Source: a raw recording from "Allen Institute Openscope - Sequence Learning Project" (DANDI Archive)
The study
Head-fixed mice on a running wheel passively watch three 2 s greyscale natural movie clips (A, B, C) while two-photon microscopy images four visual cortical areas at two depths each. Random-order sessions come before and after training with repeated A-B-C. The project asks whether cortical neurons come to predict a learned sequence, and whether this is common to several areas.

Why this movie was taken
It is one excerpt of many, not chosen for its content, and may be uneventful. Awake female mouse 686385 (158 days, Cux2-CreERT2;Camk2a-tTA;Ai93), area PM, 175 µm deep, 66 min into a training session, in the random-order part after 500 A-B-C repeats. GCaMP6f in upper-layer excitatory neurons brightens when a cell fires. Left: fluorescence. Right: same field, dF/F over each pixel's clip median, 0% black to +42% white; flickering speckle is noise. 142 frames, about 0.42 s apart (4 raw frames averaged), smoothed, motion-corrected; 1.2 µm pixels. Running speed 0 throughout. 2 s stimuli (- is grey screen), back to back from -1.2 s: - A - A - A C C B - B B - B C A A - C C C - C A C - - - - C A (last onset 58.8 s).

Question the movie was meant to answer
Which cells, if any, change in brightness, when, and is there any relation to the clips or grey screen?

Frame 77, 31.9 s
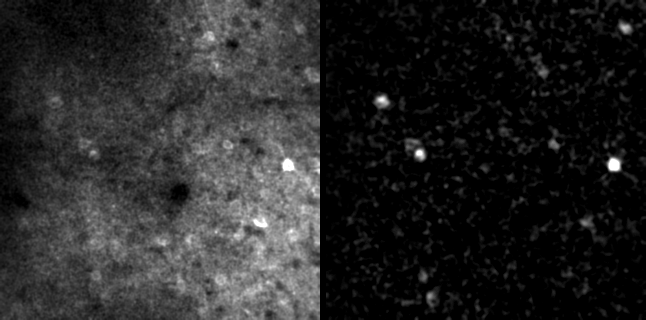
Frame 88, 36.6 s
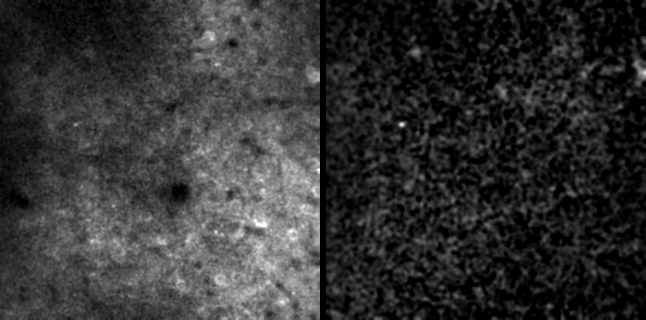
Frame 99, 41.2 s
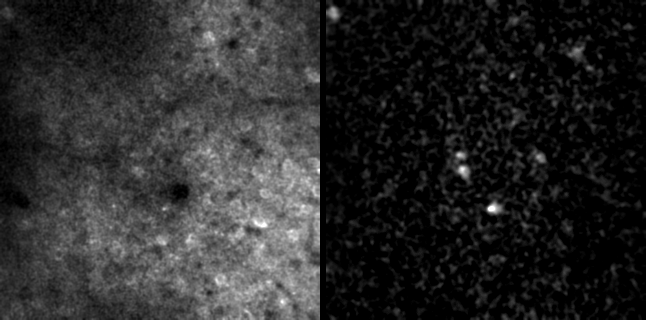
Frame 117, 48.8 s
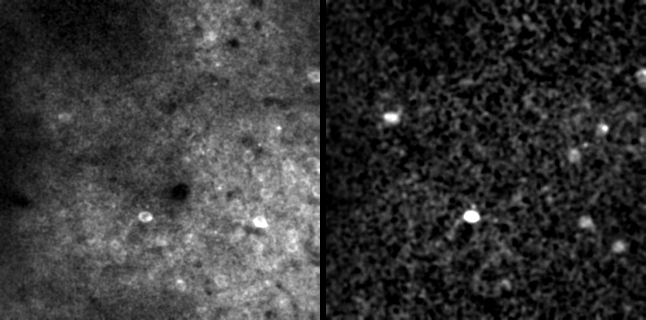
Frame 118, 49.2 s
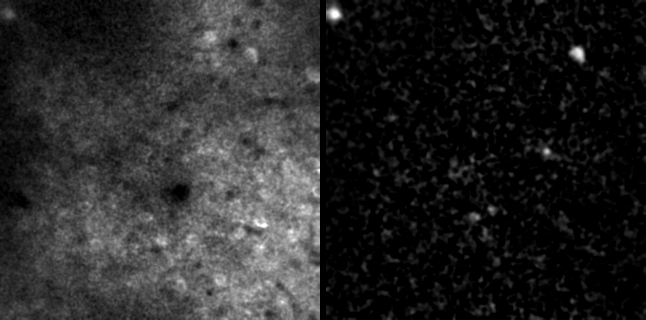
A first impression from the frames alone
A distributed group fires 0.4-1.2 s after clips end, but only in the later part of the excerpt. The same group lights after clip endings at 32.8, 40.8 and 48.8 s. Two mid-field sites bright at 42.0 s lie where faint sites appear at 33.6 s, so the group may have at least five members with changing strength. The notes found no such response after endings at 2.8, 6.8, 16.8 and 22.8 s, nor when grey followed grey. The responses follow A once and C twice. A generic offset response, a luminance or contrast change, and a signal that an expected clip is missing all remain possible. The appearance only after about 30 s is unexplained.

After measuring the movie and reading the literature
Five cells fire together when clips stop
In a visual area of one awake mouse, the same few scattered nerve cells lit up about half a second after a movie clip gave way to a grey screen, at the last three of seven such moments in a one-minute excerpt and at none of the first four, for a reason that the recording cannot settle.

Upper-layer PM neurons were imaged while clips and grey alternated at random after A-B-C training. What decides between explanations, pupil, gaze and the rest of the random block, is not available, so the cause is untested.

The observation is real. Five scattered somata rise about 0.4 s after clip gives way to grey: 5 of 5 at 32.8 and 40.8 s, 3 of 5 at 48.8 s, 0 of 5 at the four earlier endings and at three grey-to-grey changes. Thus the group answers 3 of 7 endings. A search over 245 regions that ignored the reader's cells finds three regions answering at least three endings (p=0.007; p=0.007-0.029 over thresholds) and recovers all five cells.

Could processing make it? Four-frame averaging only blurs timing to about 0.4 s, and the dF/F display cannot create responses measured in the left panel. The field does not shift. Image similarity dips during the events, but once active cells are masked only frame 81 stays slightly low, as frames without group events also do. Excerpting matters most: one minute holds seven endings, so 'only late' rests on their order.

The cells do not answer clip-to-clip changes, so they are clip-ending or grey-onset cells. Their early silence has a parallel: of five A-onset regions chosen at 28.8 s, three and four respond at 30.8 and 44.8 s, but zero or one at 0.8, 4.8, 8.8 and, truncated, 58.8 s. Field variability is also lowest at 20-50 s. I therefore favour common offset cells under a slowly changing gate, perhaps cortical state.

Several measurements go against a state gate. Variability before each ending separates effective from ineffective only for windows of 4 s or more; with 1.5-3 s the silent ending at 22.8 s looks like the effective ones. A at 4.8 s was weak after a quiet period. B and C cells show no such gating, and the number of active cells was higher in the first half. So the shared time course covers two small sets of cells, not the population.

Stimulus history remains a serious rival: 'a clip run of at least 6 s not ending in B' fits 7 of 7 endings, and strong A trials followed clips whereas the early weak ones followed grey. An omission signal is unlikely, since four endings after A or B gave nothing.

None of five movies of other mice shows such a group, though four are in AM. No source paper was found. The nearest paper opened, PMC12094227, already describes offset or rebound cells in mouse visual cortex; what is left is their intermittent, coordinated appearance in one field.

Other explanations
1. Stimulus history or last clip (about 30%). Effective endings followed unbroken runs of 8, 6, 6 s ending A, C, C; ineffective ones 2, 2, 8, 4 s ending A, A, B, B. 'At least 6 s, not ending in B' fits 7 of 7. The strong A trials followed clips (3 of 3) and the early weak ones grey (3 of 3); only the truncated A at 58.8 s, after a clip, is weak and speaks against. Ferret OFF responses shrink with shorter stimuli, but below 100 ms (PMC2441438). Not excluded.
2. Omission of an expected clip (about 6%). For: 500 A-B-C repeats just before. Against: 0 of 4 early endings, two after A and two after B; no response to unexpected clip-to-clip changes. No pre-training clip of this field to test it.
3. Gaze, blink or pupil change (about 10%). No eye data; running 0.
4. Chance alignment of a recurring spontaneous ensemble (about 7%). Windows 0-0.84 s after endings cover 9.9% of the clip, so 3 of 3 is about 0.001, uncorrected for choosing it afterwards; unbiased ROI test p=0.007.
5. Motion, focus or processing (about 2%). See the artefact checks; a transient axial shift is not wholly excluded at frame 81, but five somata with independent amplitudes at three endings do not fit it.

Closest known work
Nearest: PMC12094227 (opened at passages). Visual-cortex clusters raised between or after images; attributes visual omission responses to OFF/rebound plus possible temporal expectation. Same: cells released at stimulus end. Left as new: a five-cell group in PM that answers 3 of 7 clip endings, all late, with A-onset cells following a similar course.
PMC10849505 (opened at passages): L2/3 V1 two-photon after sequence training; gray-responsive cells, raised activity at a held-over omission, almost no omission-only cells. Differs: V1, gratings, fixed sequence.
PMC2441438 (opened at passages): ferret OFF responses shrink with shorter stimuli; other species and time scale.
PMC8397750 (opened at passages): movie-response gain varies over weeks in mouse V1; not offsets, not seconds.
PMC9020820 (opened at passages): feedback and state effects on movie responses in dLGN; suppressed-by-contrast cells firing to grey.
PMC11015011 (abstract opening only): 'offsemble' cells inactivated during stimuli; here the firing is transient after the stimulus.

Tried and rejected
- Lateral motion, duplicated frames, lasting plane change: rejected. Transient plane change: mostly rejected with active cells masked; frame 81 remains slightly low and the test misses a 1 px blur.
- Display saturation: rejected by measuring the left panel.
- Response to any stimulus change: rejected.
- Unconditional offset response: rejected in this minute, 0 of 4 early endings.
- Population-wide gate: not supported; B and C cells do not show it and activity does not rise.
- Field variability as a clean predictor: rejected, window-dependent.
- Ensemble correlated at all times: not supported; pair correlations 0.49-0.81 overall, 0.01-0.22 outside the three events.
- Same group effect in five other movies: not found.
- One run stopped on a movie with no grey-to-grey trial; fixed and rerun.

